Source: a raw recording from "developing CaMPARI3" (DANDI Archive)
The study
CaMPARI is a fluorescent calcium sensor that violet light converts permanently from green to red while calcium is high. It also dims reversibly on binding calcium, the opposite sign to GCaMP. CaMPARI1 and candidate variants were expressed in mice with viral vectors and compared by two-photon imaging.

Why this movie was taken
It is one of many recordings comparing variants. Here it is variant 18, delivered by retro-orbital injection of a PHP.N-capsid virus, in living mouse phpV18-1 (P60), visual cortex, about 140 µm deep, 950 nm excitation. It was recorded during visual stimulation, but stimulus type and timing are not stored; no violet-light time is given. Left: fluorescence (darker means higher calcium). Right: same area, fall below each pixel's 85th percentile in noise units, white for dimming. Clip 0 to 59.6 s, 150 frames, 0.4 s each (12 raw frames averaged); 172 x 172 px crop of 512 x 512, enlarged 2-fold, smoothed. Crop and excerpt were chosen using the authors' traces, not at random. No motion or bleaching correction; noise mottle, movement, bleaching, stray light or vessel shadows can appear on the right. Scale not recorded; the picture may be rotated or mirrored.

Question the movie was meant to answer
Does this variant's fluorescence change in the living cortex during visual stimulation, and if so where, when and how strongly?

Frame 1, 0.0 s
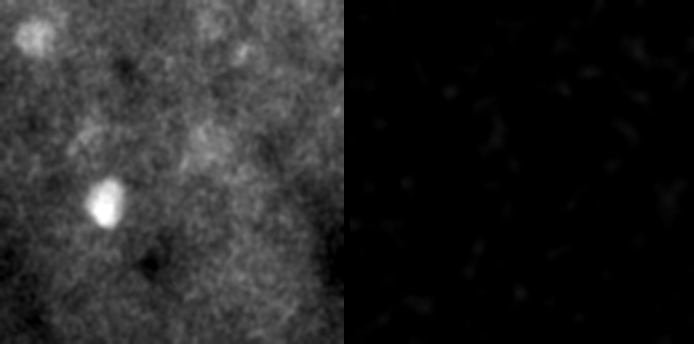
Neurons in the upper layers of mouse visual cortex, probably upper layer 2/3 at this depth, are resting at or near their low-calcium level. The tissue is a mesh of dendrites and axons (neuropil) with cell bodies set in it, fed by capillaries. When visual input makes a neuron spike, voltage-gated channels let calcium in. Calmodulin in CaMPARI variant 18 binds it and the protein dims, then recovers as pumps and exchangers clear the calcium. Calcium-dependent photoconversion needs violet light, and none is recorded here, so the reversible dimming is the readout.

The blood-borne virus has produced uneven expression: one compact cell body is very bright, a second is moderately bright, a few others barely rise above the neuropil, and the neuropil glows diffusely. The brightest cell's signal could reflect unusually high expression as well as low calcium, so brightness alone cannot rank activity between cells. Dark patches are probably vessels, their shadows or unlabelled somata.

The dimming map is almost empty, with only faint scattered flecks at noise level, so neither somata nor neuropil show a clear calcium rise yet. The test is whether visual drive produces dimming that is confined to particular cells or shared across the neuropil, and that then reverses.

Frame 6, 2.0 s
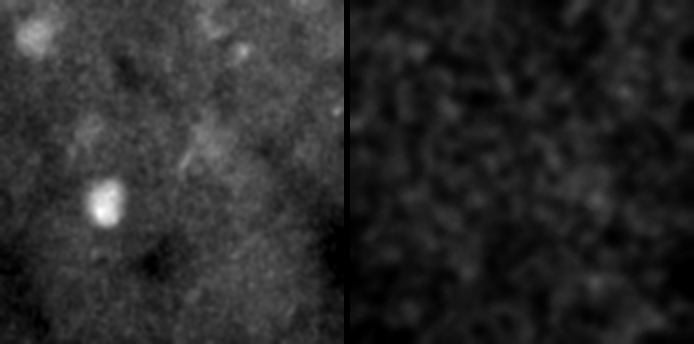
The neuropil begins a weak, shared dimming, as expected if calcium is rising in many dendrites and axons at once. The signal emerges faintly from 0.8 s, becomes a field-wide mottle by 1.2 s and strengthens to 2.0 s, when the neuropil has lost about 8% of its fluorescence. No soma stands out: the two bright cells and the diffuse, weakly expressing cell near the middle fall by about 8 to 10%, much like the tissue around them. Visual input could produce such a pattern by driving many fine processes weakly, including presynaptic terminals, without clear somatic calcium rises.

A calcium origin is not yet secure. Brighter tissue loses more light than dim tissue, so a change in stray light, which would shift everything by the same amount, fits poorly. Sideways movement is negligible. Bleaching, or extra blood absorbing light above the plane, could still dim everything in proportion. Recovery of the neuropil would argue against bleaching, but not against blood volume.

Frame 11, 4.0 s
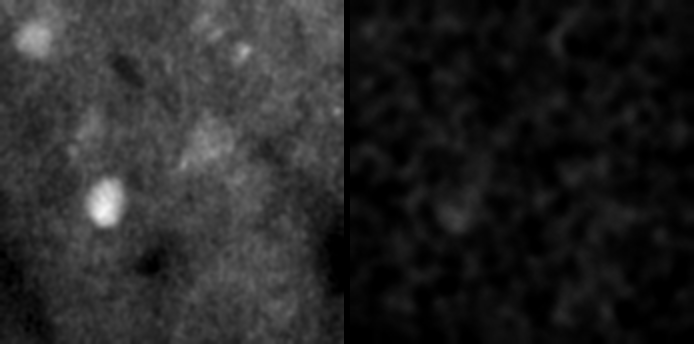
The neuropil's shared dimming starts to reverse but is far from over: it holds at 2.4 s, weakens from 2.8 s, then levels off, and by 4.0 s only about a third of the loss has been regained. If this is calcium, pumps and exchangers are clearing it slowly, weaker synaptic drive persists, or variant 18 is slow to release it. The partial return already argues against bleaching as the main cause.

The brightest neuron lags the neuropil. Its soma reaches its dimmest at 2.4 to 2.8 s, about 12% below its opening brightness, and has barely recovered at 4.0 s, so it now stands a few per cent below its surroundings. The patch is stronger over the lower half. The tissue is not moving measurably, so a small somatic calcium rise that outlasts the neuropil's is the likelier reading, although the excess is slight and its lopsidedness is unexplained. No other soma separates clearly from the neuropil.

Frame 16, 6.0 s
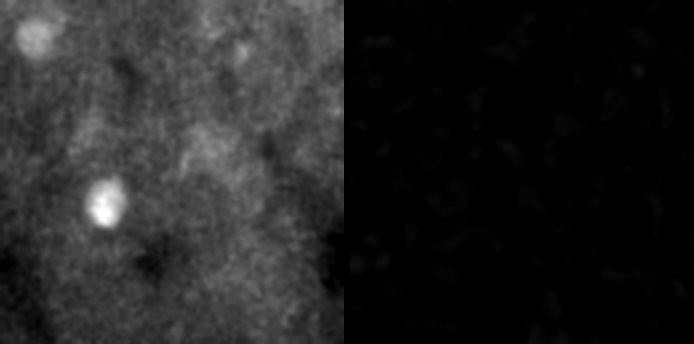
The neuropil completes its return toward the low-calcium state. It is still about 4% dim at 4.4 s, drains steadily, and by 6.0 s is within about 1% of its opening brightness, so the map is almost empty. The episode therefore rises in under two seconds and decays over about four. If this is calcium, the slow tail could reflect declining synaptic drive, slow clearance or variant 18 releasing calcium slowly. Return to the starting level rules out progressive bleaching as its cause.

The brightest neuron recovers alongside and a little behind: its dimming is still about two thirds of its deepest at 4.8 s, half or less by 5.2 to 5.6 s, and a trace at 6.0 s. The other bright cell recovers on a similar course. The small somatic signal was thus transient, as a calcium rise would be, but weak enough that surrounding neuropil must contribute part of it. No other soma shows a distinct response.

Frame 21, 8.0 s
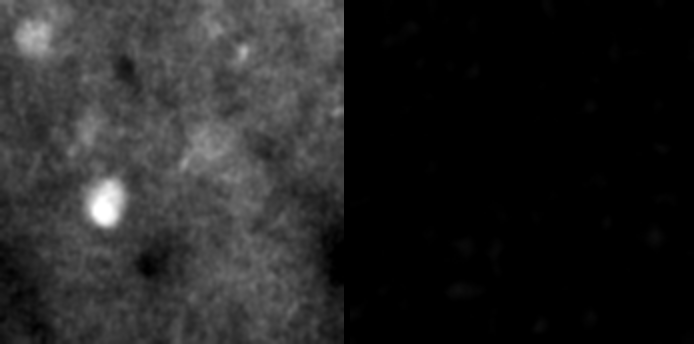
The neuropil and labelled somata stay at or near their low-calcium level, with no dimming event. The few faint flecks left at 6.0 s thin out by about 6.8 s, and those that follow change place from frame to frame, as noise would. With calcium probably near rest, most variant 18 should be calcium-free and bright, so this quiet stretch is a useful baseline for judging later responses.

The brightest soma keeps brightening, by roughly 6% between 6.0 and 8.0 s, while the neuropil gains only about 1% and the other bright cell does not brighten. The simplest reading is the slow end of this neuron's own recovery, as the last calcium is cleared and leaves the sensor. Movement is a poor explanation, because the tissue holds still sideways and its fine structure shows no progressive change. The map registers only falls, so it misses this brightening, and the true resting level of the cell is best taken at about 8 s.

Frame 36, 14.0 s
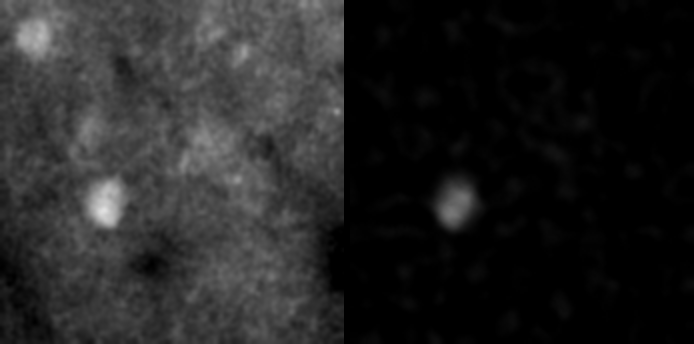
The brightest neuron now shows the first convincing somatic calcium rise. Variant 18 dims through its whole cell body, in raw fluorescence as well as on the map: a few per cent beyond the surroundings at 10.0 s, strong by 11.2 s, deepest around 12.0 to 12.8 s, and about half recovered at 14.0 s. At its deepest the soma has lost about 30% of its brightness at 8.4 s, against about 8% in the neuropil. The likely cause is spiking that opens voltage-gated calcium channels. The slow return could reflect continued firing, calcium clearance or calcium leaving the sensor.

The soma keeps its place and outline while the other bright cell dims only about as much as its surroundings, so movement, bleaching or altered illumination fits poorly. That cell may not share this neuron's drive.

The neuropil and the soma begin to fall together at about 9 s, but the neuropil is at its dimmest by 10.4 s, two seconds before the soma, and fades almost completely by 14.0 s. This resembles the episode near 2 s and could mean repeated visual input, but without stimulus times that is a guess.

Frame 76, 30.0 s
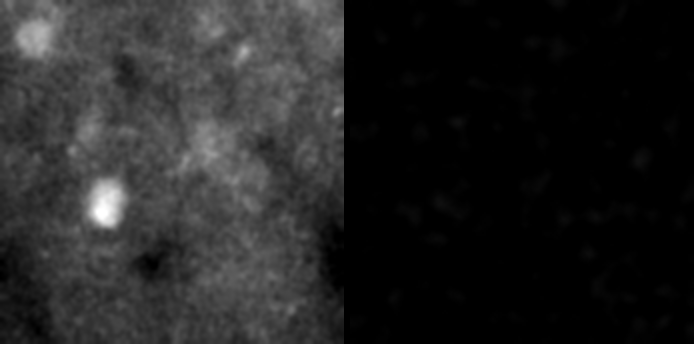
The brightest neuron recovers from its first burst and fires two further responses, one strong and one weak. Its soma is nearly back by 16.4 s. The neuropil then dims again by about 8%, lowest at 18.0 to 18.4 s; the soma starts to fall with it at about 17 s but goes on to its dimmest at 19.6 s, a loss near 28%. At 22.0 s it is dimmed about as much as at 14.0 s, and by 24.0 s it is essentially recovered. Because it had brightened in between, this is a second burst of spiking, not calcium lingering from the first.

The neuropil dims across the field once more at 26.0 s, as deeply as before, and is only about half recovered at 28.8 s. The soma falls just 12%, eases, dips slightly again near 28.4 s, and is bright by 30.0 s. This weak, long response resembles its patch at 2.4 to 4.0 s, which makes that likelier to have been a small calcium rise.

Shared episodes near 2, 10, 18 and 26 s make a repeat of about 8 s, so repeated visual input is more plausible. The neuropil responds evenly while the soma varies, which could reflect stimulus preference.

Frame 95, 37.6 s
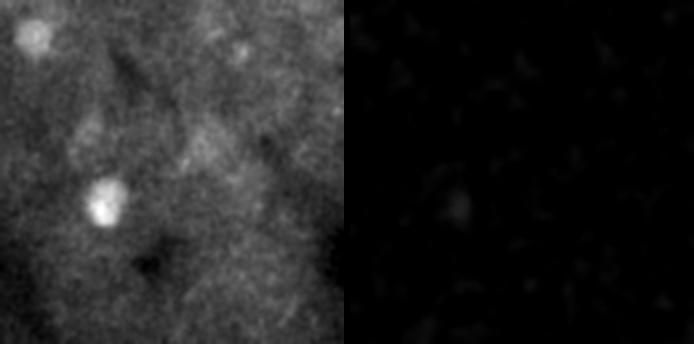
The visual cortex goes through another shared episode, in which neuropil and soma start together but the soma goes deeper and lasts longer. Calcium appears lowest around 31.2 to 32.4 s, when the map is almost empty and the brightest neuron is at its brightest. Neuropil and soma both begin to dim at about 33 s. At 33.6 s the neuron does not yet stand out on the map, but only because it starts from above the map's reference level; in raw fluorescence it has already fallen by about 9%.

The neuropil reaches its dimmest at 34.4 s, down about 9%, while variant 18 goes on dimming throughout the soma to 35.2 s, down about 22%. Probably a shared input drives many axons, dendrites and this neuron at once, and the cell's own spiking then adds calcium that builds up for another second.

The neuropil has largely recovered by 36.4 s; the soma is about half recovered by 36.8 s and nearly so at 37.6 s. Onset near 33 s supports the repeat of about 8 s, though stimulus locking remains unproven. The other bright cell again dims no more than its surroundings.

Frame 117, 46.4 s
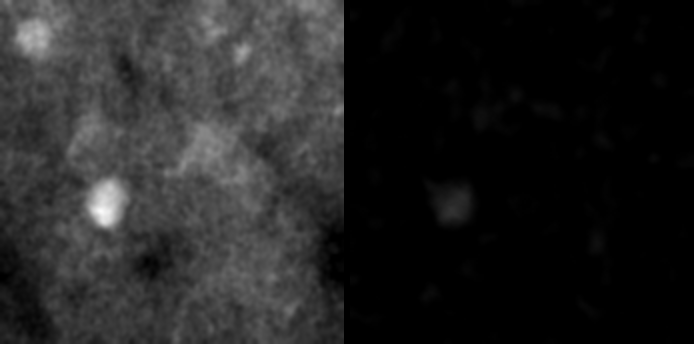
The shared calcium response returns and outlasts itself in one neuron. Cortex is near its low-calcium state at 39.2 to 40.4 s, with the map almost empty. Neuropil and the brightest soma start dimming together at about 40.8 s. By 42.0 s the neuropil is at its lowest, about 8% down, and the soma already stands out at twice that. The next seconds separate them: the neuropil fades through 43.6 s and is weak by 44.8 s, while the soma bottoms at 42.4 to 42.8 s, about 21% down, and stays strongly dimmed, in raw fluorescence too. After a slight return it dips again at 44.8 s, as the neuropil keeps recovering, and is a little more than half recovered at 46.4 s. A second dip points to renewed or continued spiking after a brief, shared synaptic input; slow clearance alone would give a smooth return.

Onset between 40.4 and 41.2 s again fits a repeat of about 8 s. The other bright cell dims only a little more than its surroundings at 42.0 s, no more than regional scatter allows, and does not persist, so the sustained response is selective.

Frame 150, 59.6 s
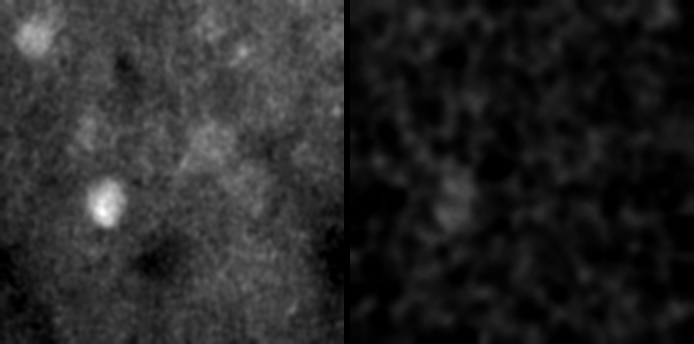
The cortex completes one more shared response and begins another as the clip ends. The soma finishes its earlier recovery by about 47.6 s. Neuropil and soma start dimming together near 49 s: the neuropil is lowest at 50.0 to 50.4 s, about 8% down, and the brightest neuron at 51.2 s, about 17% down. The soma then holds almost level to 52.4 s while the neuropil recovers, and is half recovered only near 54.0 s, probably because this cell keeps firing after the shared input wanes. By 55.6 s variant 18 is bright again throughout, so bleaching still cannot explain the dips.

The neuropil dims anew from 56.8 s and is lowest at 58.4 s, which again fits the repeat of about 8 s. The brightest soma starts with it and reaches about 14% down by 58.8 s, a weak response by this cell's standards. At 59.6 s the neuropil has begun to recover and the soma has barely done so when the clip ends.

So the sensor reports reversible dimming, weak and shared in neuropil, stronger but variable in one neuron. Visual drive is the likeliest cause, but without stimulus times it is unproven.

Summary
Neurons of visual cortex spike when driven, calcium enters through voltage-gated channels, and CaMPARI variant 18 binds it and dims. The sensor brightens again as calcium is cleared. Without recorded violet light, this reversible dimming is the readout.

The neuropil, a mesh of axons and dendrites, dims by about 8 to 9% across the field near 2, 10, 18, 26, 34, 42, 50 and 58 s. Each fall takes under two seconds and recovery about four to six. The repeat is a regular 8 s.

One brightly labelled neuron starts dimming with the neuropil every time, within the time resolution, but with its own depth: about 12% in the first episode, 30% and 28% in the next two, 12% near 26 s, then 22, 21, 17 and 14%. Its soma bottoms up to two seconds after the neuropil and usually outlasts it, probably through its own spiking. It becomes bright again between episodes, so progressive bleaching cannot explain them. No tissue movement was measurable.

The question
Yes for the change itself. Variant 18 fluorescence falls reversibly in living cortex: strongly in one soma, deepest around 12 and 20 s, and weakly in the neuropil at each episode. The other bright cell dims only about as much as its surroundings. Percentages are of recorded brightness, whose background level is unknown and whose brightest core is sometimes clipped, so true falls are probably larger.

Visual drive is well supported but not proven. A recording 20 µm deeper in the same mouse shows the same 8 s rhythm, starting at the same point of the cycle counted from the start of recording; recordings from two other mice lack a regular one, so the imaging alone does not impose it. Closely related work showed eight grating directions for 4 s each, with 4 or 8 s of grey between, five times over (PMC9871923); forty 8 s trials would nearly fill this recording. In mouse visual cortex neuropil responses to gratings are more reliable than somatic ones (PMC5519560), as here. One responding cell, in a crop chosen from the authors' traces, cannot rank this variant.

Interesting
1. The neuron's response varies while the neuropil repeats: its two strongest responses are consecutive, with moderate ones three to five episodes later. If successive episodes were gratings stepping through eight directions, the second group would lie near the opposite direction, as orientation tuning predicts. Variation is clear; tuning is a guess, as stimulus order is unknown. Test by aligning many randomised repeats to stimulus identity.

2. The soma's time course varies. At 26 to 29 s and 42 to 46 s it dims in two phases, the second after the neuropil has begun to recover and still present once local neuropil is subtracted. Renewed spiking, perhaps as a stimulus continues or ends, is possible. Good confidence in the pattern, low in the cause. Test with simultaneous cell-attached recording.

3. The shared dimming might not be all calcium. Neuropil and the second cell dim by nearly the same fraction, as blood absorbing light would also produce, and gratings do lower calcium-insensitive GFP fluorescence in layer 2/3 of mouse visual cortex (PMC12119086). Added stray light fits poorly, because brighter tissue loses more. The quick fall and the early start of recovery favour calcium, moderately. Test with a calcium-insensitive fluorophore.

